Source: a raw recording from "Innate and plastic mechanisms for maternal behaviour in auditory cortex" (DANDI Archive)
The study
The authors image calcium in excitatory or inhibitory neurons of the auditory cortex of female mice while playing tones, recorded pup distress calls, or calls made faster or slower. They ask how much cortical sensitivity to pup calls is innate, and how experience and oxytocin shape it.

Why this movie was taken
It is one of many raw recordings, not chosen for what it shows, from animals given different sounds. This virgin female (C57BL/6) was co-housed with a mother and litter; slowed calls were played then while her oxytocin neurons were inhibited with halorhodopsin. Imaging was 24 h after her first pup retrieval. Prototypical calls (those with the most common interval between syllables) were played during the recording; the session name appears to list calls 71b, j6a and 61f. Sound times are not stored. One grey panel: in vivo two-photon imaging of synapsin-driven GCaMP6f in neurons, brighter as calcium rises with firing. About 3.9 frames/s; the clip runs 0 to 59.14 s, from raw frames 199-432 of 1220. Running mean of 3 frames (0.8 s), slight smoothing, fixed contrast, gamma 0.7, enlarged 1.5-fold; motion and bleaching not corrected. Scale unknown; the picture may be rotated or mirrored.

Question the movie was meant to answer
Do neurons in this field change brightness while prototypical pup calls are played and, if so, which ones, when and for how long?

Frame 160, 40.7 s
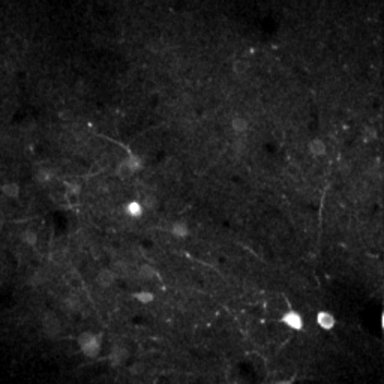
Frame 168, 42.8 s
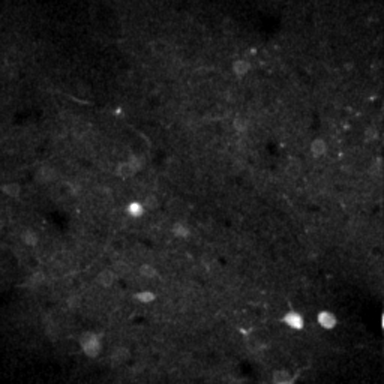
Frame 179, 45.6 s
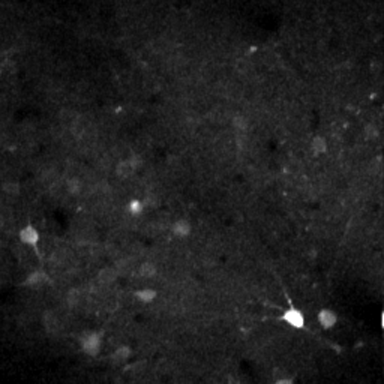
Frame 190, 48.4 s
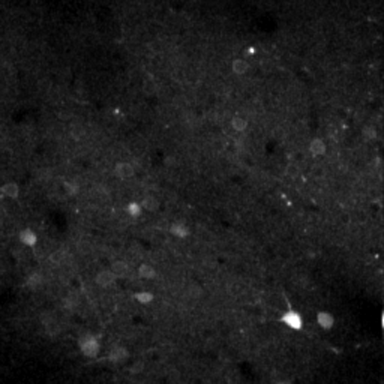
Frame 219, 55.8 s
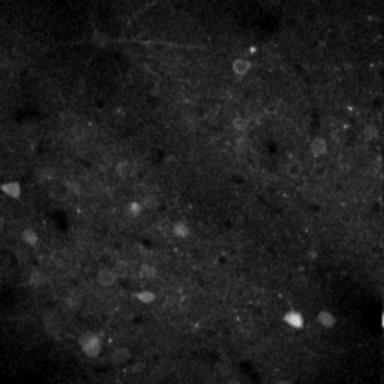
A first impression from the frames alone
Round neighbour's dark nucleus fills in after its cytoplasm lights, and the soma then takes more than ten seconds to fade. At 40.5-40.7 s the cytoplasm is a bright ring around a dimmer nucleus. By 42.2-43.8 s the centre has largely filled, and by 45.6 s the soma looks uniform. It is still raised at 48.4-50.7 s and approaches rest only near the end, with no obvious second burst. GCaMP6f should clear much faster after a short burst. The cell looked filled rather than ringed at rest, so some sensor probably sits in its nucleus, and nuclear signals are known to be slower. The order could show calcium reaching the nucleus late, as in signalling to gene expression. It could also be slow sensor kinetics in a filled cell, or continued firing.

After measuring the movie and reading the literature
Neuron's centre fades more slowly than its rim
In one brain cell of a living mouse, the centre of the cell body, where its nucleus should lie, brightened less than the rim at first and then stayed bright about twice as long; other cells in the same field did the same to varying degrees, so this is probably the ordinary slow signal of a nucleus and not something special to this cell or to pup calls.

Two tests narrowed this finding and come first. A ring-shaped neuron with little sensor in its nucleus also shows a rising core/rim ratio, in 5 of 7 events in at least one of two time windows, so filling of the nucleus is not required. In two other mice, 0 of 4 informative filled cells with an unclipped core show it; the five that do have clipped cores. The claim is therefore about this cell and this field.

In the target the pixels are clear. It is quiet until 39.4 s, then fires what looks like one strong burst. At rest the core is brighter than the rim. The rim rises by 6002 units and the core by 4303; the core's increment is 0.46 of the rim's at frame 157, equal at frame 168 and about double near the end. Half-decay is 2.9 s in the rim and 5.6 s in the core. The same cell, in a second recording, gives 2.6 v 5.1 s and 2.8 v 5.9 s, although one of those events weakens with a smaller mask. The reader's filling-in and fade beyond ten seconds are real, but the core does not start measurably later: the lag is below one frame. What comes late is the core's share of the light.

In this field, 15 of 15 events in 7 filled or half-filled cells have a higher ratio 6-11 frames after the peak, 14 beyond baseline noise. A model of prompt light plus a slowed copy of the rim gives 3.7-4.0 s for the target, 1.3-5.5 s for the other filled cells, and 0.3-0.4 s for the single ring cell. That hints that filled nuclei are slower, but one ring cell cannot prove it.

Processing does not explain the target: averaging treats rim and core alike, clipping of the rim understates the effect, and control somata keep their shape. At the same rim level the core is 2.4 times brighter while falling than rising, so an instantaneous sensor curve fails.

The likely cause, inferred, is a nucleus that follows the cytoplasm in damped, slowed form. Slow sensor, mixed light from other depths and continued firing remain possible contributors. Nuclear identity, calcium itself, pup calls and gene control are untested; sound times are absent.

The source paper could not be opened. Print already says that nuclear-filled GCaMP neurons decay slowly and that filling is common after viral expression; one study found no nuclear delay and equal decay. The practical lesson: a whole-soma trace can overstate how long such a cell responds.

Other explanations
1. Slow sensor, not slow calcium, in the core. Sensor buffering in a filled cell would give the same traces. An instantaneous saturation curve is ruled out in the target by the two limbs; slow kinetics are not. 0.35, overlaps with the best account.
2. Mixed light: the core at depth and the rim see different cytoplasm, neighbours or neuropil, with rim sectors of unequal speed (half-decay 1.3 to 3.1 s). This could explain why a nucleus-poor ring cell also shows rising ratios. 0.2.
3. Continued firing. For: ring constant 5.2 s is long for GCaMP6f (established knowledge), and other rims half-decay in 0.5-2.1 s apart from round133 (2.8 s). Against: smooth decay, and it would not alone change the core/ring ratio. Part of the long rim tail 0.3; the ratio change 0.05.
4. Depth shift, motion, averaging or clipping. Controls hold; ring clipping understates the effect. 0.03 in the target. For clipped cores of other mice it is a real possibility.
5. A signal to genes specific to pup calls: untested, no sound times. 0.02.

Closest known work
Nearest opened: PMC7606991 (passages). It states, citing Tian et al. 2009, that nuclear-filled GCaMP3 neurons have reduced activity-evoked changes and prolonged decay. Same: filled neuron, slow decay. Differs: other sensor; no rim-versus-core time course in the passages read. Left as new: only the within-soma time course in one field of auditory cortex.
PMC9699699 (opened, passages): nuclear GCaMP gathers over weeks in vivo; cells with nucleus/cytosol ratio above 0.8 count as filled and respond less. Same: filled somata in virally labelled cortex. Differs: no rim-core lag in the passages read.
PMC1950097 (opened, passages): in hippocampal neurons calcium crosses the nuclear envelope without measurable delay and with equal decay. Agrees with no resolved onset lag; disagrees with the slower core here. Different method (uncaging, chemical indicator).
PMC4177405 (opened, passages): filled nuclei after AAV, and faster signals in transgenic mice, which the authors say may reflect less sensor.
PMC4957432, PMC4405540 (not opened; openings only): nuclear and cytosolic calcium can differ, in a model and in heart cells.
Tian 2009, Chen 2013, Zariwala 2012 could not be opened.

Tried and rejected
Claim that the nucleus-excluded cell lacks the effect: withdrawn. Claim that it repeats in other mice: withdrawn. Late onset of the core: not resolved; lag 0.17 s in the target, and inconsistent in others, from -0.35 s (on the tail of an earlier event) to +0.23 s. Depth shift, one-pixel misplacement: rejected. Instantaneous nonlinearity: rejected in the target.
Constant ratio, and low-pass without prompt part: worse fits. A fine process of the cell as a nucleus-free reference: too noisy.
Against or weakening: the second-movie event at frame 160 depends on segmentation: 1.14 and 1.09 with the automatic small mask, 0.74 to 1.30 with a larger one, 0.57 rising to 1.0 with the mask from the main movie. Rim sectors are uneven. round133 starts core-heavy, its ratio falling 2.07 to 1.35 before rising. c72 ends where it began (1.19 and 1.19), though it reads 1.24 +- 0.04 under the later rule. Errors cover baseline noise only.
Processing: a symmetric 3-frame mean and smoothing act alike on both regions, blur onset by up to 0.8 s, and cannot double a decay of several seconds. The 59-s excerpt cuts off the return to rest. The fixed contrast clips the brightest target pixels and, in other mice, many cores.

